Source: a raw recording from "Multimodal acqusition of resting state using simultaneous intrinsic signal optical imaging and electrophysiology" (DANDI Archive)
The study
The sensorimotor cortex of two anesthetized squirrel monkeys was recorded at rest over 35 sessions, by intrinsic signal optical imaging and a 32-channel linear electrode array at the same time. The collection was made so that spontaneous blood-related fluctuations can be compared with local neural activity.

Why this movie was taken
It is one session of many, not chosen for what it shows. Adult male monkey CS (15 years), motor/premotor recording site, array inserted, no stimulus. No dye is used: 630 nm reflectance is imaged. Left panel: a still, contrast-stretched reference photo of the surface vessels, repeated in every frame. Right panel: reflectance change (dR/R); mid-gray is none, darker usually means more deoxygenated hemoglobin, brighter less, a slow and indirect sign of neural activity. Harsh black-and-white speckle is likely glare, the electrode or noise. Fixed contrast, -0.027% to +0.027%. The excerpt is raw frames 501-820 of 1810 (2 per second), averaged in pairs: 160 frames, 0-159 s, about 1 s apart. The data were already processed by the authors, apparently filtered to slow fluctuations, then smoothed by 0.7 px. No motion correction was added. Single cells are not resolved; the electrical recording is not shown; scale is unknown, and the view may be rotated or mirrored.

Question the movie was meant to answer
Does the reflectance of the cortical surface change at rest without a stimulus, and if so, where, when and in what spatial pattern?

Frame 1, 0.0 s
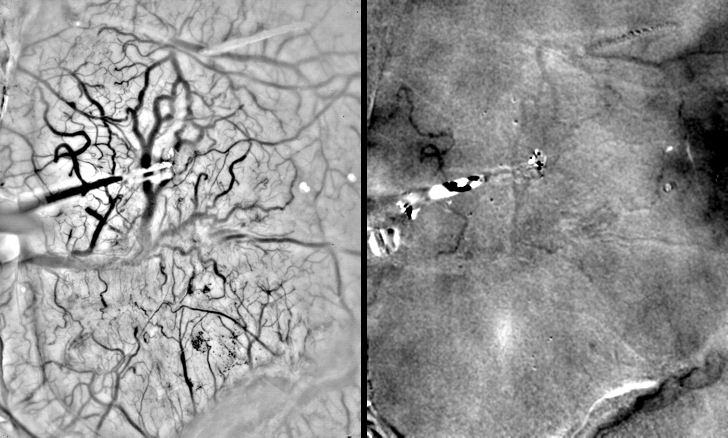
The motor/premotor cortex of this anesthetized monkey is a sheet of neurons and glia fed by surface arterioles that dive into a capillary bed and drained by veins; the reference photo shows this branching network, with the electrode array lying across it. Active neurons and their synapses consume oxygen, while neurons, astrocytes and vascular muscle together adjust arteriole diameter. At 630 nm, deoxygenated hemoglobin absorbs far more than oxygenated, so reflectance tracks the balance between oxygen use, blood supply and blood volume, typically lagging activity by seconds. With no stimulus, the test is whether this balance fluctuates on its own, and where.

Now most of the cortex sits near its reference level, with weak mottling, so few regions are far from their neighbours. A swing shared by the whole field could not show, because bright and dark balance almost exactly, as if the frame average had been subtracted. The main exception is the tissue at the margin opposite the array's entry, which is clearly darker and probably holds more deoxygenated blood, though uneven edge illumination could contribute. A coiled vessel beside the shaft and a long vessel running toward the dark margin also stand out darker than their surroundings, suggesting a vascular component, perhaps venous. A small brighter patch lies in the cortex across the large transverse vessel. Paired bright and dark rims along the exposure's edge more likely reflect slight tissue movement. One frame cannot establish neural origin.

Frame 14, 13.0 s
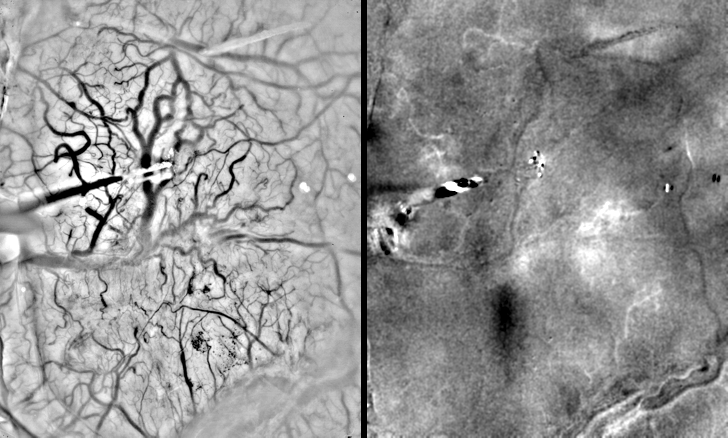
Without a stimulus, the blood-oxygen balance changed over seconds, and in different directions in different places. Beyond the array tip, cortex along a branch of the large transverse vessel brightened from about 4 s, sharpened by 9-11 s and persists, implying less deoxygenated hemoglobin, probably because oxygenated inflow outpaced consumption. A fine branching vessel across the transverse vessel brightened later, by 11-13 s, and the coiled vessel beside the shaft switched from dark to bright; more oxygenated blood in these vessels is plausible, but caliber changes or movement are not excluded. The earlier bright patch across the transverse vessel faded, then became strongly dark, opposite to its neighbours, so part of the signal is local. This does not rule out a brain-wide swing: the field average stays at zero, and removing it can itself make neighbours look opposed, as it does in fMRI (PMC4923135).

A dark band along the transverse vessel, paired with a bright rim, came and went, possibly through dilation or slight displacement. The dark margin largely cleared, which argues against fixed uneven illumination there. Slow vasomotion and spontaneous neural activity both remain possible drivers.

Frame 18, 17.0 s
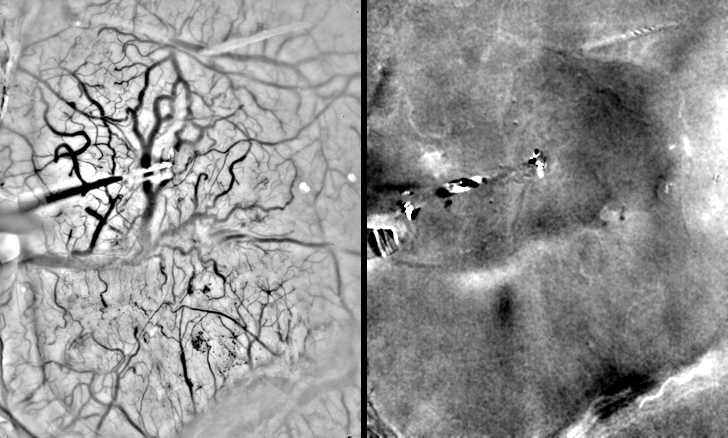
The blood-oxygen balance reversed locally within about 4 s. The patch beyond the array tip lost its brightness steadily from 14 s and is nearly neutral now, so its gain in oxygenated blood was transient, and the fine branching vessel faded with it. Meanwhile the cortex between the array tip and the far margin darkened and spread, which suggests that deoxygenated hemoglobin or total blood volume rose there.

That darkening stops sharply at the transverse vessel, where a bright band lengthened and shifted toward the array-base side. A border that follows a vessel hints at a vascular territory, though vessel narrowing or slight displacement could also brighten the band. The dark focus just across the vessel is shrinking.

The far margin, dark at the start, is now strongly bright. Because the dark-bright pair along the exposure's edge intensified over the same seconds, slow tissue movement or surface fluid may contribute there. The smooth, regionally opposed changes fit slow vasomotion or neurovascular responses, but do not separate them.

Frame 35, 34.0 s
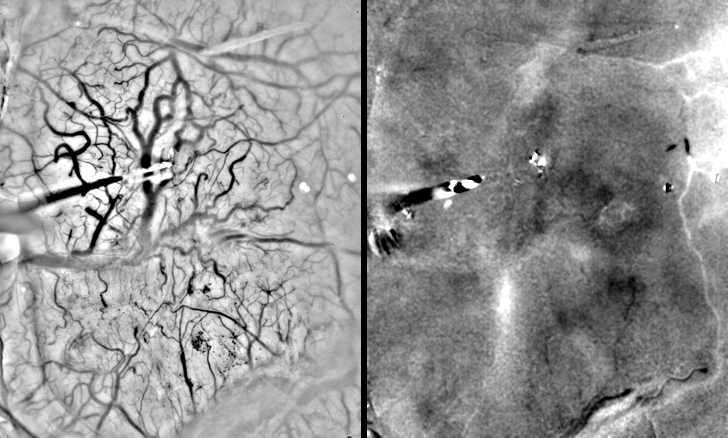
Two cortical sites swung back and forth, so at least part of the resting signal rises and falls repeatedly. The patch beyond the array tip brightened again from about 20 s, peaked at 25-27 s and gave way to patchy darkening by 31 s, repeating its earlier gain in oxygenated blood. Across the transverse vessel, the former dark focus turned bright by 21-22 s, dark by 26-28 s and is now a bright streak. Its roughly 12 s spacing lies near the ~0.1 Hz oscillation reported on human cortex, possibly vasomotion (PMC6099526). But almost nothing faster than 0.1 Hz survives in these data, so prior filtering may itself favour this pace, and there are too few cycles to call it a rhythm.

A branching vessel beyond this streak emerged dark at 28 s, peaked near 31 s and is fading, while tissue at its branches stays dark. This suggests a vein draining a deoxygenated patch, though dilation could look similar. The transverse vessel brightened alongside the tip patch, then faded; a vessel along the far margin brightened afterward. The exposure edge reversed contrast, so movement or fluid still confounds that margin.

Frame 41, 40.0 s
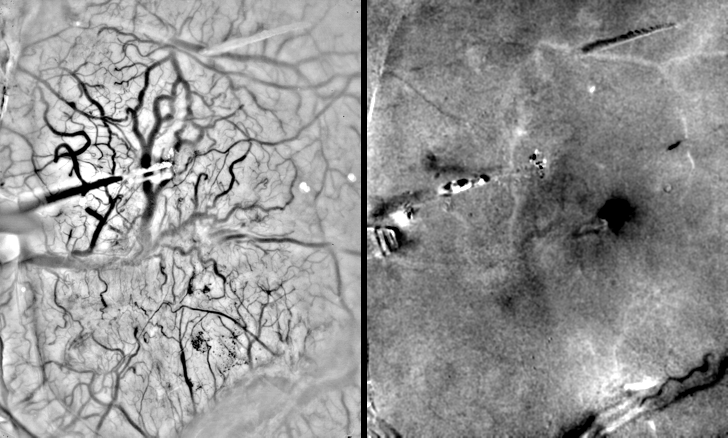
The patch beyond the array tip, twice a site of brightening, has become the strongest dark focus in the cortex. Its bright, ring-like remnant faded by 37 s; small dark fragments appeared beside it at 38 s, then merged into one dense focus with a soft halo by 40 s. Deoxygenated hemoglobin probably built up there within about 3 s, through falling inflow, rising oxygen use or pooling of venous blood. A short neighbouring vessel carries paired bright and dark edges, which suggests a change in caliber or slight displacement, but vessels across the field showed little sign of displacement as the focus formed. A local surface-fluid change remains possible; reversal would favour a transient blood response. The display is saturated, so the true size is unknown. The site is dark just when its earlier 15 s spacing would have brought a third brightening, which argues against a simple regular oscillation.

Across the transverse vessel, the bright streak faded by 38 s into diffuse darkening, its site reversing again. The dark patch at the branching vessel cleared and the vessel itself reversed, standing out bright by 40 s within brightening tissue, so vessel and tissue changed together. Beside the shaft, tissue at the coiled vessel's loops darkened by 36 s, while the rest of the coil stayed faintly bright.

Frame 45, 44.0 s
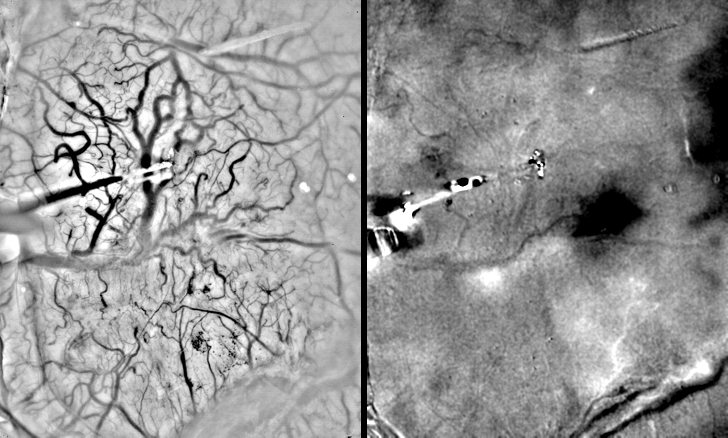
The blood-oxygen imbalance beyond the array tip is still growing rather than reversing. Its dark focus widened mostly toward the array through 43 s, then slowed, engulfing the short bright-and-dark vessel. Because the display is saturated, this may be deepening as much as true spread. Its straight border on the transverse-vessel side follows a thin vessel, suggesting a vascular limit, although surface fluid held along the vessel could look similar.

The transverse vessel darkened next, first near the focus and by 42-44 s as a line toward the array base. If it is a vein, it may be draining deoxygenated blood from the focus; dilation or displacement are alternatives.

Across that vessel, the diffuse dark patch faded while a compact bright spot emerged beside it. Brightening also spread around the branching vessel farther on, the one that was dark at 31 s, and vessel and tissue peaked together at 43-44 s. Oxygenation therefore probably rose there as it fell in the focus, with no measurable delay between tissue and vessel. The far margin darkened abruptly from 42 s, bordered partly by a bright vessel. Its speed and edge position leave movement or fluid plausible.

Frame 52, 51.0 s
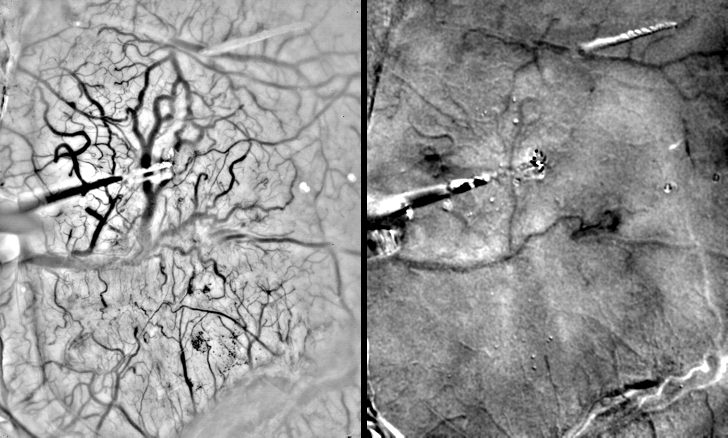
The blood-oxygen imbalance beyond the array tip has reversed. The dark focus held until about 46 s, then shrank inward and is now little more than a hooked vessel and its small loops, continuous with the transverse vessel. Recovery favours a transient blood response, probably oxygenated inflow catching up with consumption, though surface fluid draining along the vessel could look similar.

The transverse vessel stayed dark as the focus cleared, supporting the idea that it is a vein draining deoxygenated blood. However, vessels along the opposite edge, on the array's other side, were already dark by 46 s, before the focus began to clear, and a branch joining the transverse vessel from near the array tip followed by about 48 s, so the focus cannot be the only source. A wider venous change, such as lower oxygenation or larger blood volume, is plausible. Fine vessels across the field also show their strongest edge relief so far at 49-51 s, as the shaft's contrast changes, so slight displacement probably contributes.

Across the transverse vessel, the bright tissue spread along its border by 46-48 s, then faded to near neutral. The dark far margin cleared abruptly after 49 s.

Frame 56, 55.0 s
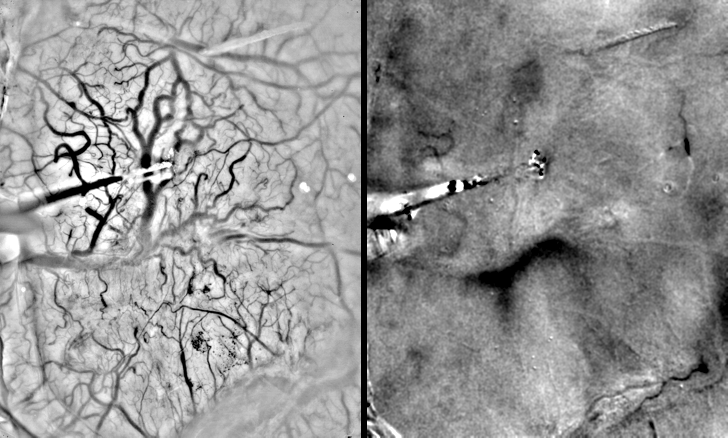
The blood-oxygen imbalance has moved across the transverse vessel: tissue on its far side, bright at 46-48 s, is now strongly dark. Two faint foci appeared there at 52 s, merged by 54 s and deepened by 55 s, with a prong reaching away from the vessel. Deoxygenated hemoglobin or blood volume probably rose there. The dark band's edge is sharp beside the vessel but diffuse away from it, which again hints at a vascular territory boundary; pooled surface fluid or slight bending of the cortex along the vessel could also shade it.

The transverse vessel, its branch and the opposite-edge vessels faded together, favouring a shared, transient venous change over drainage from the old focus alone, although the edge relief that suggested displacement faded over the same seconds. That focus has cleared to slightly bright, so the two banks of the vessel are again opposed. On the array's other side, near the opposite edge, a compact dark patch grew from 53 s between branching vessels. The vessel along the exposure's edge flipped from bright to dark, where movement remains possible.

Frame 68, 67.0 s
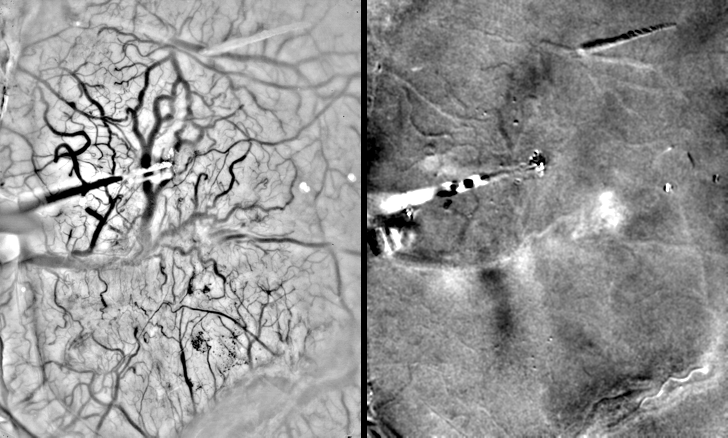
The deoxygenated band across the transverse vessel has broken up while cortex beyond the array tip regained oxygenated blood. The band stayed strong until about 59 s, then split into two foci. The one nearer the bright patch faded first, and the array-base one shrank by 63-65 s, leaving a dark strip running away from the vessel beside a brighter one. This piecemeal clearing suggests separately supplied territories recovering at different times, though draining surface fluid could look similar.

The patch beyond the tip brightened from 57 s, peaked at 60-61 s, shrank until 65 s and is now enlarging again, its third brightening, at uneven intervals. The transverse vessel brightened only by 65-67 s, following the patch as it did during the earlier darkening; this revives local venous drainage as an explanation. Some finer vessels toward the far margin brightened from 63 s, but the coiled vessel and other fine vessels on the array side darkened by 65-67 s, so vessel changes are regional rather than one shared rise. Edge relief strengthened over the same seconds, so slight displacement may contribute.

The exposure-edge vessel and its bright bank reversed together after 63 s, consistent with displacement or fluid as well as blood changes.

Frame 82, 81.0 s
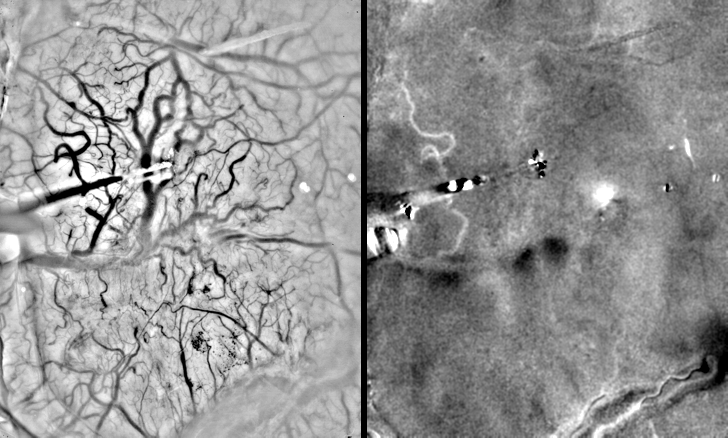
Both banks of the transverse vessel gained oxygenated blood together, so their earlier opposition is not a fixed rule. The patch beyond the array tip kept re-brightening and peaked at 70-72 s. The far bank joined it, peaked around 72-74 s, faded by 79 s, and gave way to two compact dark foci by 81 s, while a fainter dark patch lay nearer the array base. The pair formed close to two of the spots where this bank began to darken at 52-53 s, but the strongest focus of that episode, nearer the array base, did not recur. This partial repetition suggests locally controlled supply, perhaps by neighbouring diving arterioles, though fluid pooling at the same spots could recur too. The patch outlasted the bank but shrank to a small core.

Around the coiled vessel, tissue brightened at 72-74 s; the vessel then sharpened and stayed bright after the tissue dimmed. This order fits a vein carrying away better-oxygenated blood. A second fine vessel across the shaft brightened as well. Neither shows a clear opposite-signed rim, which argues against displacement, but narrowing could look similar. The exposure's edge still reverses in paired bands, so movement remains possible there.

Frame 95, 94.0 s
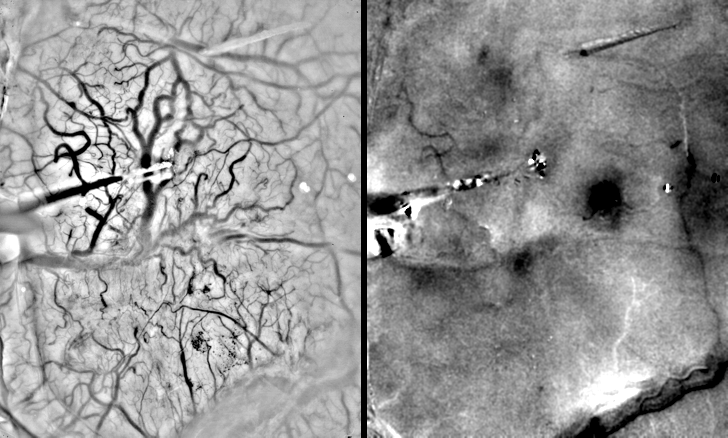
The cortex beyond the array tip has lost oxygenated blood again, turning its brightening into a second strong dark focus about 50 s after the first. Small vessel loops on its transverse-vessel side darkened first, at 83-85 s, while the bright core survived; the core was gone by 88 s, and the dense focus formed by 90 s, peaked at 91-92 s and has since drawn in slightly. Recurrence at the same loops, again after brightening, suggests a local supply-and-drainage unit. Whether it truly overshoots and undershoots is less clear, since filtering to slow fluctuations adds opposite swings around any strong one, and fluid collecting there could recur too. Fine vessels showed almost no edge relief as the focus formed, which argues against movement.

The vessel along the far, distant margin darkened by 83 s, before this focus, which strengthens the case for a wider venous change. Across the transverse vessel, the paired foci dissolved by 88 s, yet only the array-base one of the pair clearly returned, so the two can act separately. Farther out, the branching vessel and its surrounding tissue brightened together from 91-92 s, so their order does not test drainage. The coiled vessel turned dark late, as nearby tissue developed diffuse dark patches. The exposure's edge still carries opposed bands, so movement remains possible there.

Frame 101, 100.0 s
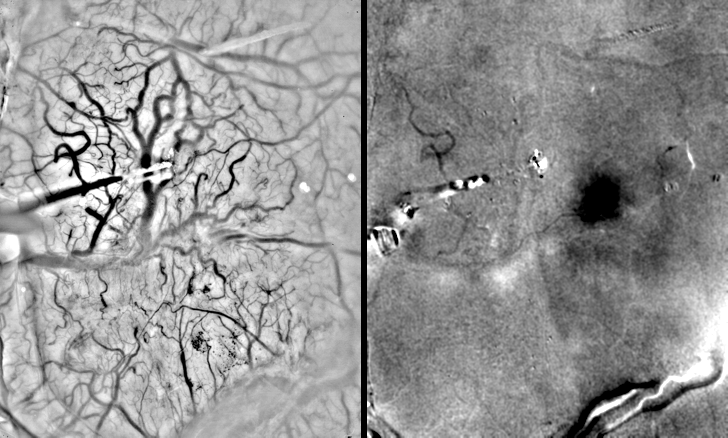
The dark focus beyond the array tip is sustained locally. It partly cleared on its loop side until about 96 s, then widened slowly and its soft halo grew, a second pulse in the same place, while the distant-margin vessel and the dark tissue behind it cleared by 99-100 s. A shared venous swing therefore cannot alone maintain the focus. At 99-100 s a thin dark vessel appeared between the focus and the transverse vessel, probably a venule carrying deoxygenated blood outward, though dilation or fluid along it could look similar.

Across the transverse vessel, the array-base focus faded by 96 s and a compact bright spot replaced it nearby. Farther along that bank, tissue darkened from 97-98 s and spread toward the branching vessel, ending at a straight border on its array-base side, which again suggests separately supplied territories. The branching vessel stayed bright slightly longer than its surrounding tissue, then faded, fitting drainage. The coiled vessel stayed dark as nearby patches cleared. The exposure edge's bands reversed again, so movement remains possible there.

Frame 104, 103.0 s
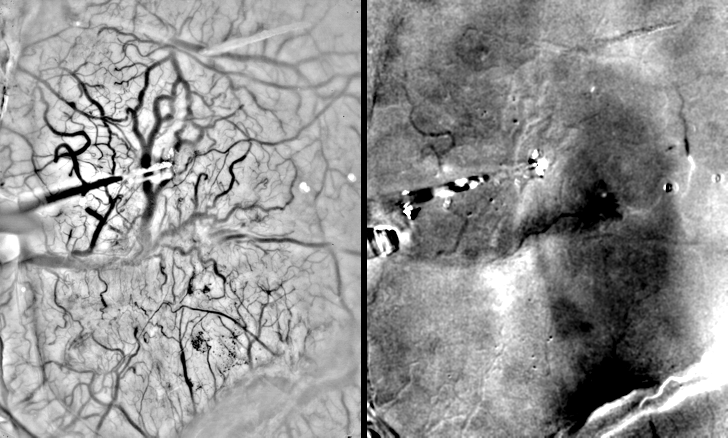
Oxygenation is now falling across a much larger territory, taking in both banks of the transverse vessel beyond the array tip. The darkening across that vessel strengthened at every step from 101 s and joined a dark patch growing inward from the exposure's edge. Deoxygenated hemoglobin or blood volume probably rose regionally. Within it, the venule leaving the old focus thickened and darkened, and by 102-103 s the branching vessel, bright at 94-99 s, emerged dark, both consistent with veins carrying deoxygenated blood.

The old focus, by contrast, is breaking up on its side away from the transverse vessel, while darkness extends along the venule toward that vessel, so local recovery may be starting inside a wider fall.

The straight array-base border stayed in place as tissue beside it brightened, and a second straight border sharpened on the distant side. Separate supply could explain this, but edges this straight, with ripple-like relief near the tip, also fit surface fluid or slight brain movement, which weakens my territorial reading. Along the distant margin the tissue brightened, and the vessel split: its stretch toward the opposite edge turned dark while its longer stretch toward the exposure's edge turned bright. Opposite signs along one vessel suggest glare or displacement as much as blood.

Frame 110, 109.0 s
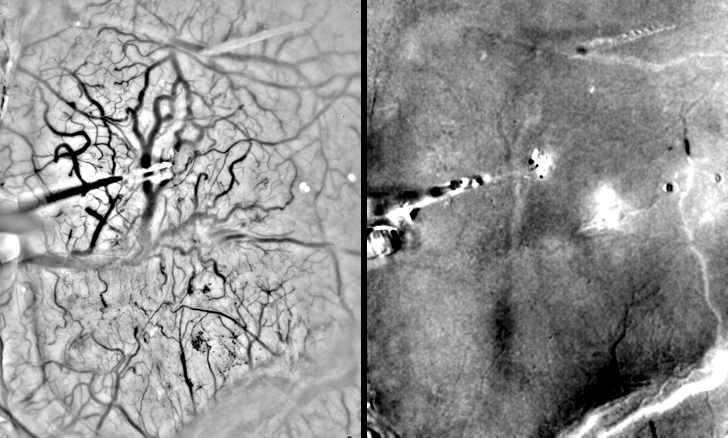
Oxygenated blood is returning to the cortex beyond the array tip, confirming the local recovery suspected earlier. A bright point inside the dark focus at 103-104 s expanded outward and by 109 s had replaced the focus with a strong bright patch. The venule leaving it stayed dark until about 107 s and then faded. Tissue recovering before its outflow fits venous drainage, and the start from a point suggests inflow through a small local supply, perhaps one diving arteriole, although draining fluid remains possible.

Across the transverse vessel, the regional darkening was deepest near 105 s and then thinned, while the branching vessel stood out most against it at 108-109 s and is still dark. It is probably a vein still carrying deoxygenated blood as its tissue recovers. The straight border and the ripple relief faded together, so surface fluid or movement may have contributed to both.

The distant-margin vessel, brightening along most of its length since about 101 s with the tissue beside it, stood out more sharply from 107 s, suggesting a wider venous change. On the array-base side, the formerly bright bank dimmed and an elongated dark focus formed beside it from 107-108 s, so the imbalance continues elsewhere.

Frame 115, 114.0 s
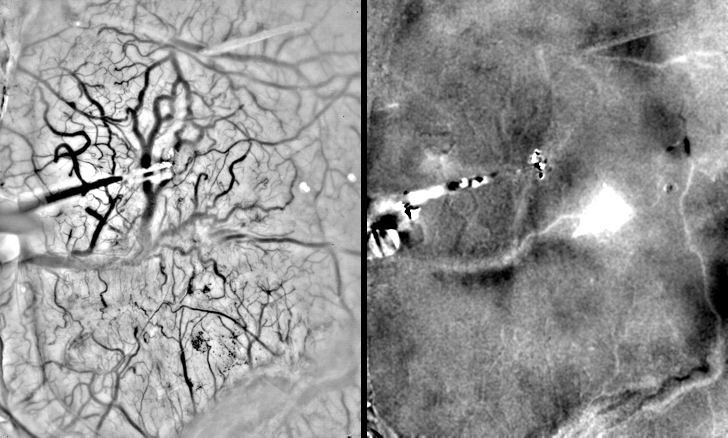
The recovering cortex beyond the array tip is now probably sending better-oxygenated blood into its veins. Its bright patch is still widening, though more slowly since about 112 s, and by 111 s the formerly dark venule leaving it had turned bright. The transverse vessel brightened from the same moment and strengthened toward the array base by 114 s. Tissue leading vessel supports local drainage, though venule and larger vessel are not separated in time here. The dark strip now flanking the transverse vessel exaggerates its contrast and leaves narrowing or slight displacement possible.

Across that vessel, the branching vessel faded after its tissue cleared and is now faintly bright, strengthening its reading as a vein. The elongated dark focus first reached up to the transverse vessel by 111 s, then cleared from its far end, leaving darkness along the bank; pooled fluid could retreat this way too.

Tissue on both sides of the distant-margin vessel darkened from 110-111 s while the vessel stayed bright, so oxygenation is probably falling there first. The bright band at the exposure's edge thinned beside a new dark edge, where movement remains possible.

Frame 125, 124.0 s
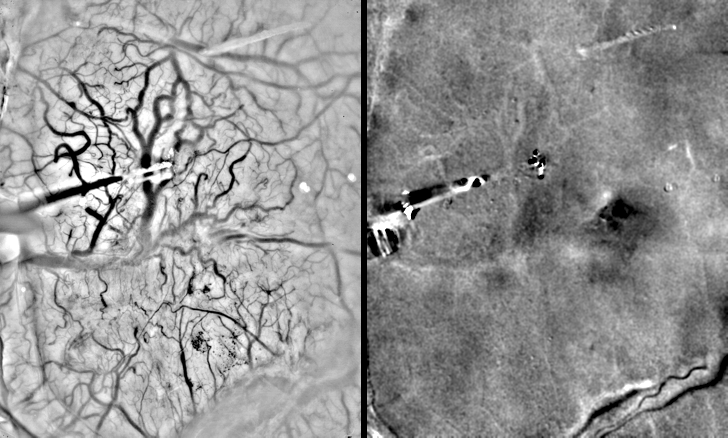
The cortex beyond the array tip is losing oxygenated blood again, the third such reversal, after about 40 and 90 s. Its bright patch held until 117-118 s, shrank to a core by 121 s and is now a dense dark focus with a speck of brightness. The small loops on its transverse-vessel side darkened first, at 121-122 s, as they did before the second focus. This repeated order favours a local supply-and-drainage unit, but the uneven spacing argues against a regular oscillator.

The venule and transverse vessel faded by 119 s, while the patch was still bright. Simple drainage predicts the opposite, which weakens that reading, although saturation could hide an earlier decline in the tissue; the patch was already shrinking by 118-119 s.

Across the transverse vessel, the sector that darkened at 103 s brightened weakly within the same straight border, most at 117-119 s, then faded by 124 s. A fixed border with either sign suggests a supply territory, though fluid remains possible. The coiled vessel brightened briefly around 119-122 s, while the distant-margin tissue recovered.

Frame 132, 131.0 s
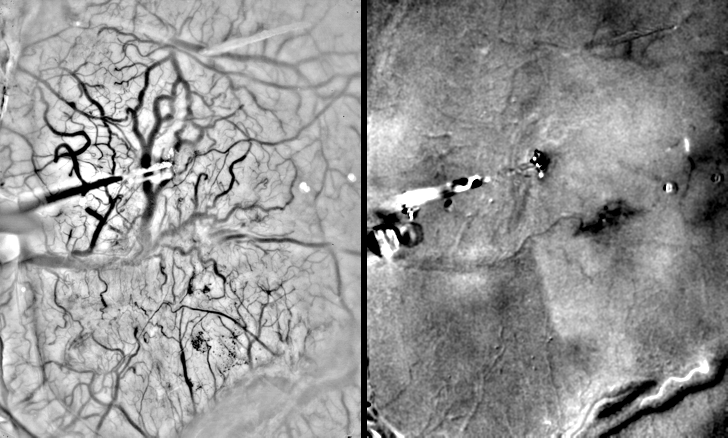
The third dark focus beyond the array tip has already passed its peak, and its deoxygenated blood now seems to be confined mostly to vessels. The focus swallowed its last bright speck and became densest around 126-128 s; then its soft halo cleared, leaving the irregular small loops dark. The venule leaving it emerged dark at 128-129 s and is now continuous with a thin dark line along the transverse vessel toward the array base. Tissue before outflow, with vessels outlasting tissue, again fits venous drainage. Vessels at the distant margin and along the opposite edge darkened over the same seconds, however, so a wider venous change probably adds to it.

Cortex around the focus brightened broadly, including the straight-edged sector across the transverse vessel. That border sharpened together with ripple relief near the tip and followed a contrast reversal of the shaft, as movement or surface fluid would predict, so I rely less on the supply-territory reading I favoured at 124 s.

